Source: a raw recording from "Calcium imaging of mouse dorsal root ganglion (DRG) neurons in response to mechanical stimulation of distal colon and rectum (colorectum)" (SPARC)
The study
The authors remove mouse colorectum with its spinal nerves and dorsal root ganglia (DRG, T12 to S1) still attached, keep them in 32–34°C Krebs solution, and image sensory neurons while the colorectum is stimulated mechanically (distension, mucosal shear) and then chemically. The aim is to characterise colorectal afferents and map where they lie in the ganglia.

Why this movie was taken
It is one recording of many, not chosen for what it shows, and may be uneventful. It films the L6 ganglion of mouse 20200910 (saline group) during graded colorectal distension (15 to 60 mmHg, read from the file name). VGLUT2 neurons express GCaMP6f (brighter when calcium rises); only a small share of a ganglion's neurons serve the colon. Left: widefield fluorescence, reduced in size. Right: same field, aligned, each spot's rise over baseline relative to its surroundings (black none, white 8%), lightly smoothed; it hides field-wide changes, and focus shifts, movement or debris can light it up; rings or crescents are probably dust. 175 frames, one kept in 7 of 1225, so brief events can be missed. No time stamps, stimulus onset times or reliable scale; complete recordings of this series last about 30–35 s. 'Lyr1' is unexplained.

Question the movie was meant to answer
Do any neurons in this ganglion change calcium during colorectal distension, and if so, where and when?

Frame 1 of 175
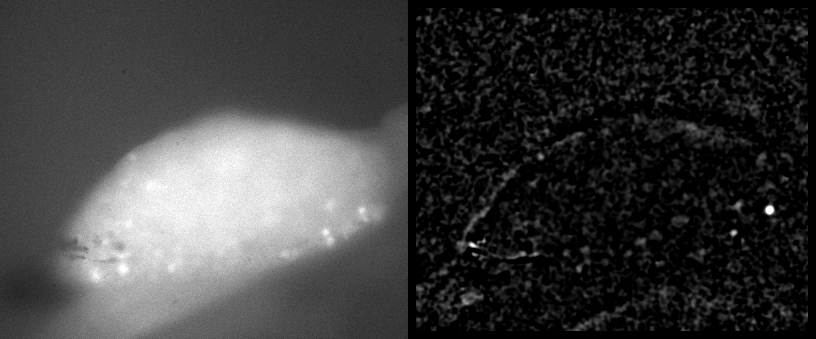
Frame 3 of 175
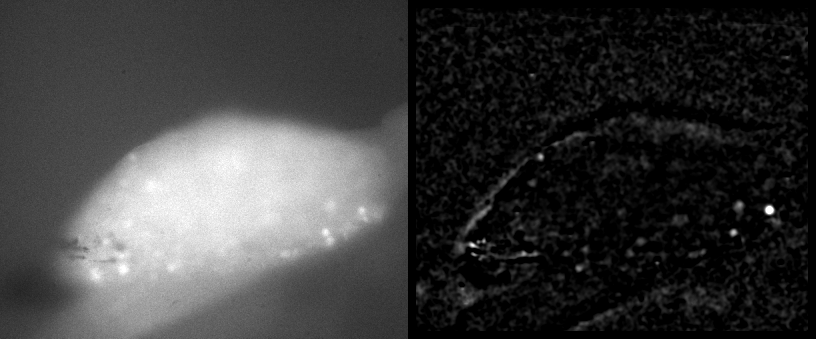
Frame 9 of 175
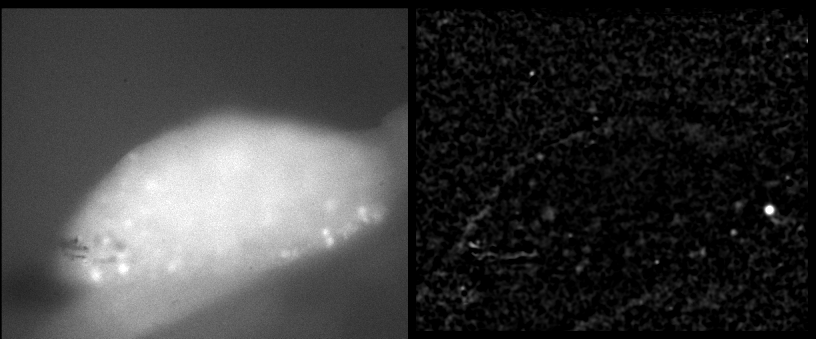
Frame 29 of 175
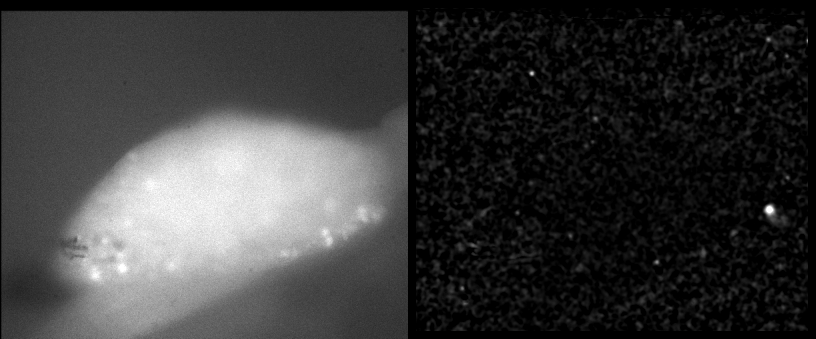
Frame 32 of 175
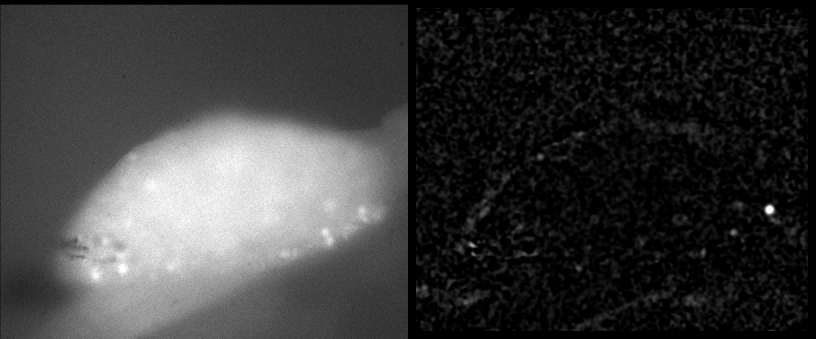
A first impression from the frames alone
A sensory neuron carries a large calcium signal that takes over 10 s to clear. Seen: the soma is already saturated on the change map at frame 1, stays saturated through the first displacement, is dimmer by frame 45, is weak by 70-73 and is lost in the flicker by about 98-105. My notes measured its contrast with its surroundings at matched rest positions as 33, 25, 12, 8 and 6%, while neighbours changed far less. Established: GCaMP6f in DRG somata in this kind of preparation usually recovers in 1-2 s (PMC6513768). Inference: either firing outlasts an event before the recording, or this cell clears a very large load slowly (store release, mitochondrial buffering, damage at the ganglion edge, indicator near saturation). The event that loaded it was not filmed.

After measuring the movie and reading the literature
One ganglion neuron dims slowly over fifteen seconds
In a mouse sensory ganglion still connected to the gut, one nerve cell body was already bright when filming began and faded over about 15 seconds, far more than anything else in view; it was probably recovering from activity before the recording, but that activity was not filmed.

What the cell was doing before frame 1 is unknown, and the tests that would tell slow calcium clearance from continued firing (onset, spikes, nerve block) cannot be run on this file. What can be settled is whether the fading is real, and it is, in one cell of one movie.

In this preparation GCaMP6f transients at 0.5 Hz last 1.31 s, and fluorescence usually returns within 1-2 s. A soma at the right end of the L6 ganglion was bright at frame 1 and faded far more slowly. At matched rest positions its excess was 21, 15, 5, 1 and 0% of the final level. Its loss, 0.206, compares with 0.044 for the next largest spot and noise of 0.004. The spot keeps place and size and is not clipped.

The first reader named a refutation: neighbours losing the same, or a fall only in steps of position or focus. Five of five bright neighbours lost only 2.6-5.9% raw, against 19%. The target falls significantly inside displaced epochs 1, 2 and 3, while position is steady; about two thirds of the fall lies inside steady epochs. The remaining third falls at transitions, where motion contributes, and the short rest epochs are individually inconclusive.

The four displacements grow in size and match the papers' four 5-s pressure steps, giving about 0.2 s per kept frame, a half-fall of 8.0 s and 90% at 14.8 s. No clear step-locked rise is seen, so this is not evidence for a colorectal afferent. The fall starts slowly and then steepens: shoulder models fit rest frames better than an exponential, though within steady epochs the steepening is only about two standard errors. If real, part of the delay may come from a near-saturated indicator or continuing input, so 'over 10 s to clear' overstates what is known.

A declining calcium load is the best explanation (~75%). Rupture of an edge cell remains possible (~15%): the cell is invisible at the end, and the two other layer recordings show no in-focus cell there. None of the five other movies shows a comparable fall. Early fluctuations do not exceed late ones, so firing is not shown.

Neither the record nor the source-paper text I read reports it; a cell that only declines would escape its detection rule (inference). The nearest known result is the shoulder on recovering calcium transients in cultured sensory neurons, attributed to mitochondria. Pumps and load shape decay in DRG cells. What is left as new is a single, uncaused-on-film example in an attached ganglion: sound, but of modest interest.

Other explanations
1) Tapering firing (~25%): smooth fall and shoulder; no excess fluctuation seen, fast spikes unresolved. Not excluded.
2) Loss of GCaMP from a damaged edge cell (~15%): bright, never recovers, becomes invisible. Against: constant shape, no obvious dark hole at the end (centre 166; up and left 152-165 at 4-10 px; a bright neighbour below confounds this). The ring 5-8 px away dims as the cell fades (172 to 163) with no leak-like rise, but blur from the soma contributes to it. Not excluded.
3) Focus or motion as the main cause (~3%): rejected by significant falls inside steady epochs 1-3; contributes to transitions and to the bumps at frames 32-39 and 66-72.
4) Photobleaching, including a bleachable autofluorescent body (~4%): neighbours lose 2.6-5.9%. Shared bleaching is rejected; an unusual body is not.
5) Debris or dust (~3%): fixed within 1 px in tissue coordinates while tissue shifts up to 26 px; debris stuck to tissue is not strictly excluded.

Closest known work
Nearest: PMC3481352 (opened, passages), dissociated rat sensory neurons: a shoulder or plateau on the falling limb of a calcium transient is taken as mitochondrial buffering, and such traces were excluded (two criteria together removed 25% of neurons). Same: shoulder, slow fall. Differs: cultured cells, brief high-potassium load.
PMC6513768 (opened, passages and Results/Discussion): same group and a similar preparation. GCaMP6f usually returns to baseline in 1-2 s, stated about action potentials; summation above 0.5 Hz; size varies with storage and buffering. Differs: known stimulus; comparison with an unknown load is unequal.
PMC6709205 (opened, passages): GCaMP6s, PV+ DRG neurons; bigger transients after longer trains; pumps set decay, mitochondria matter at large loads. Differs: indicator, cell class.
PMC11017743 (opened, passages): lidocaine reveals the true lower baseline of spontaneously active DRG neurons. Differs: in vivo, inflamed, GCaMP6s.
PMC2000672 (guessed id) was not available.
LEFT AS NEW: only that one such cell appears in an intact ganglion still attached to colon, without a filmed cause.

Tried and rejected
Regressing every pixel on displacement distorted the target trace, since decline and displacement overlap; matched-rest and within-epoch measures replaced it. Automatic half-decays of 1.0-1.6 s for the target are motion bumps at frames 36, 66, 99. Ordering the layer recordings by brightness was not decisive.
POSITIVE CONTROL: the same ratio method finds transients elsewhere: Lyr2 and Lyr3 half-decays 0.4-1.6 s; weak main-movie cell 1.2-1.8 s; 20200618 0.4-1.4 s plus one of 2.6 s truncated by the end; 20200124 0.6-2.0 s. These are smaller signals, measured to the next trough, which shortens them; motion affects some.
COULD PROCESSING MAKE IT? Not the change panel: all main measures use the left panel. Size reduction and keeping 1 frame in 7 cannot create a 15-s fall in one spot but can hide spikes. The local ratio removes field-wide changes, but the raw trace falls too. Widefield haze dilutes the percentage, so true dF/F is unknown. The excerpt does remove the onset.

